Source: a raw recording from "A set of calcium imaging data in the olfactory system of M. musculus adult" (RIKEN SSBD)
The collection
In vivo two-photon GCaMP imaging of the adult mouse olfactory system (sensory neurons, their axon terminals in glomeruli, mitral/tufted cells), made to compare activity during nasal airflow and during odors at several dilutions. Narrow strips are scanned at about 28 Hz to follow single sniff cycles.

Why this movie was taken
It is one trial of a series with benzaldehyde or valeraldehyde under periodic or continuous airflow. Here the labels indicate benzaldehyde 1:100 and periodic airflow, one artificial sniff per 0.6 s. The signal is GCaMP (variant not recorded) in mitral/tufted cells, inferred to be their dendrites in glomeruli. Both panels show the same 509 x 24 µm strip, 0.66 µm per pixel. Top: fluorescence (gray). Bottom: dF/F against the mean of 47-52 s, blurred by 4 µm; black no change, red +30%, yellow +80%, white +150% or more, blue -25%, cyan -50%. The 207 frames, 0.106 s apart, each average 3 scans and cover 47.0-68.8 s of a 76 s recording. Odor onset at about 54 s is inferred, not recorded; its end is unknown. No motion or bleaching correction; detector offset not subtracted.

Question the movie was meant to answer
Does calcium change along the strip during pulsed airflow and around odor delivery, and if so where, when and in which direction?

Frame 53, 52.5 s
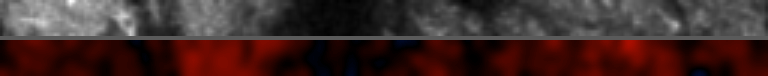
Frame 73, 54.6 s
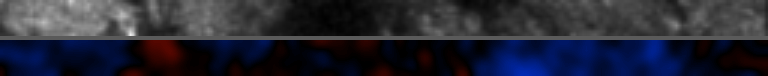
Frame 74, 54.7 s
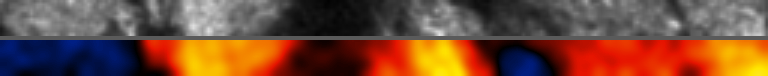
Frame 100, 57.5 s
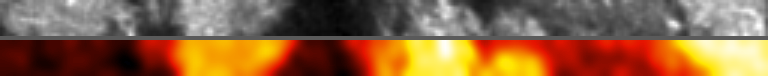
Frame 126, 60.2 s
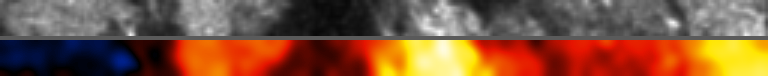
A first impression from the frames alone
A broad neuropil region answers only the first odor sniff fully. Seen: it climbs from about -8% to about +145% on the first sniff. From the second sniff on it peaks near +30–35% and empties to baseline between pulses, while the adjoining far-end and central tufts hold large responses. Inference: the drop happens within a single 0.6 s cycle and locally, so gradual adaptation across the nose explains it poorly. Depolarization block of strongly driven sensory axons, presynaptic GABA-B or dopamine inhibition, or fast periglomerular inhibition could act as a first-sniff filter.

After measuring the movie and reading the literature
One glomerulus answers mainly the first odor sniff
In one mouse smell-centre field, a patch of nerve endings lights up strongly on the first sniff of benzaldehyde and answers only weakly from the second sniff on while its neighbours keep answering, in 3 of 3 trials; with a second odor the drop is milder, and its cause was not tested.

What decides the cause could not be tested: these files have no sensory-terminal imaging, concentration series, drugs or odor-concentration record. The observation itself holds.

Seen: one patch about 75 um wide, probably a single glomerulus, brightens like its neighbours on the first benzaldehyde sniff and then answers weakly. The second peak is 0.21 of the first, against 0.82-1.11 in six neighbouring regions. The fall after the first sniff is ordinary; the second rise is what is missing. All 12 tiles of the patch agree.

It repeats in 3 of 3 benzaldehyde trials (0.21, 0.24, 0.18) and is milder in 3 of 3 valeraldehyde trials (0.64, 0.58, about 0.40), though first peaks are similar in the periodic ones. So the loss depends on the odor and is graded. All six trials share one field, probably one animal. It is not total: in periodic benzaldehyde the later rhythm is larger than before odor (30 against 18.7%; 28 against 18%), so some odor response remains.

Could the processing make it? Averaging three scans (0.106 s) and the 4 um blur act equally on neighbours and cannot remove one patch's second peak. The excerpt includes about 7.6 s before odor and the whole odor period. The color panel clips near +150% and so understates the first peak; gray values are nearly unclipped in the patch. Drift is at most 0.1 px in the patch of the main movie.

Cause (inferred): receptor-specific adaptation of sensory input fits best, about 50%. The reader argued that adaptation across the nose explains a local drop poorly, but each glomerulus collects one receptor type, so adaptation in the nose can be local in the bulb (established knowledge). Evidence against leaning harder: onset lag favours it only relative to G1, not central; the weaker airflow rhythm after odor is shared by left, G1, G1b and tuft; the post-odor dip is absent in the two periodic valeraldehyde trials. Presynaptic inhibition (23%), postsynaptic inhibition (15%) and delivery overshoot (11%) stay open. Against overshoot are tuft, G1 and valeraldehyde-driven central; for it, the weakly driven left region declines to about 0.3 in periodic benzaldehyde.

The source paper could not be read. The nearest paper opened, Moran et al. (PMC8059884), already reports adaptation across inhalations that depends on glomerulus, odor and concentration, with M/T calcium following glutamate. PMC8578712 shows that glomerular circuits contribute. What is left is one glomerulus that has lost about 80% of its response by the second sniff: a clear example of a known kind.

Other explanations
(1) Presynaptic GABA-B or dopamine inhibition, about 23%: untested. For: local, fast; in print GABA-B block raises the second-inhalation glutamate response. Against: central and far, as strongly lit, keep their second peak. (2) Postsynaptic periglomerular or interglomerular inhibition, about 15%: untested, not excluded. Against: troughs stop at baseline during odor; in print suppressed M/T calcium nearly always accompanies less glutamate. (3) Delivery overshoot read out only by an unsaturated glomerulus, about 11%: no concentration record. Against: unclipped tuft and G1 in benzaldehyde give 1.11 and 0.89, and weakly responding central in valeraldehyde gives 0.96 and 0.89. For: the left region, weak in benzaldehyde (+30%), is at 0.76-0.82 on sniff 2 and about 0.3 later in the periodic trials. (4) Movement, focus, bleaching, clipping or display processing, about 1%.

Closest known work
Nearest opened: PMC8059884 (Moran 2021; passages). Same: glomerulus-, odor- and concentration-dependent adaptation across inhalations in M/T dendrites, with calcium following glutamate; many pairs become 'highly adapting' at higher concentration. Differs: their index compares the first with the second-to-last inhalation and they image glutamate. Left as new: only the size of the drop by the second sniff in one glomerulus, measured beside the airflow rhythm under periodic and continuous flow. PMC8578712 (opened): APV+NBQX reduces adaptation after the first inhalation; GABA-B block raises the second-inhalation response by 15-48%. Differs: drugs, glutamate. PMC8092659 (opened): states that receptor neurons fire on first exposure and become unreliable or silent near 5 Hz; behaviour, no bulb imaging, and the rate here is 1.67 Hz. PMC6397952 (opened): concentration-change coding in M/T spikes across sniffs. Lecoq 2009 (PMC6666444): not open, known by title and citation only. PMC4585128: search result only, habituation after 30 s odor.

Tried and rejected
Motion, saturation, repeated frames: rejected. Haze as the whole later residual: rejected for periodic benzaldehyde (2.0 of 11.2 units); in continuous benzaldehyde it could be up to 1.6 of 3.9. Phase shift as a sign of block: uninformative. My earlier supports from onset lag and post-odor rhythm: withdrawn as evidence for the mechanism after checking neighbours. Rise-from-trough ratio as a better measure: rejected, because sustained glomeruli score low simply by not emptying (G1 in valeraldehyde 0.06). 'First-sniff only' as a fixed property: rejected by valeraldehyde (3 of 3 milder). Over the whole odor period the contrast is weaker: in Val 23 late/first is 0.42 in the patch and 0.47 in central, and the left region in benzaldehyde falls to about 0.3.

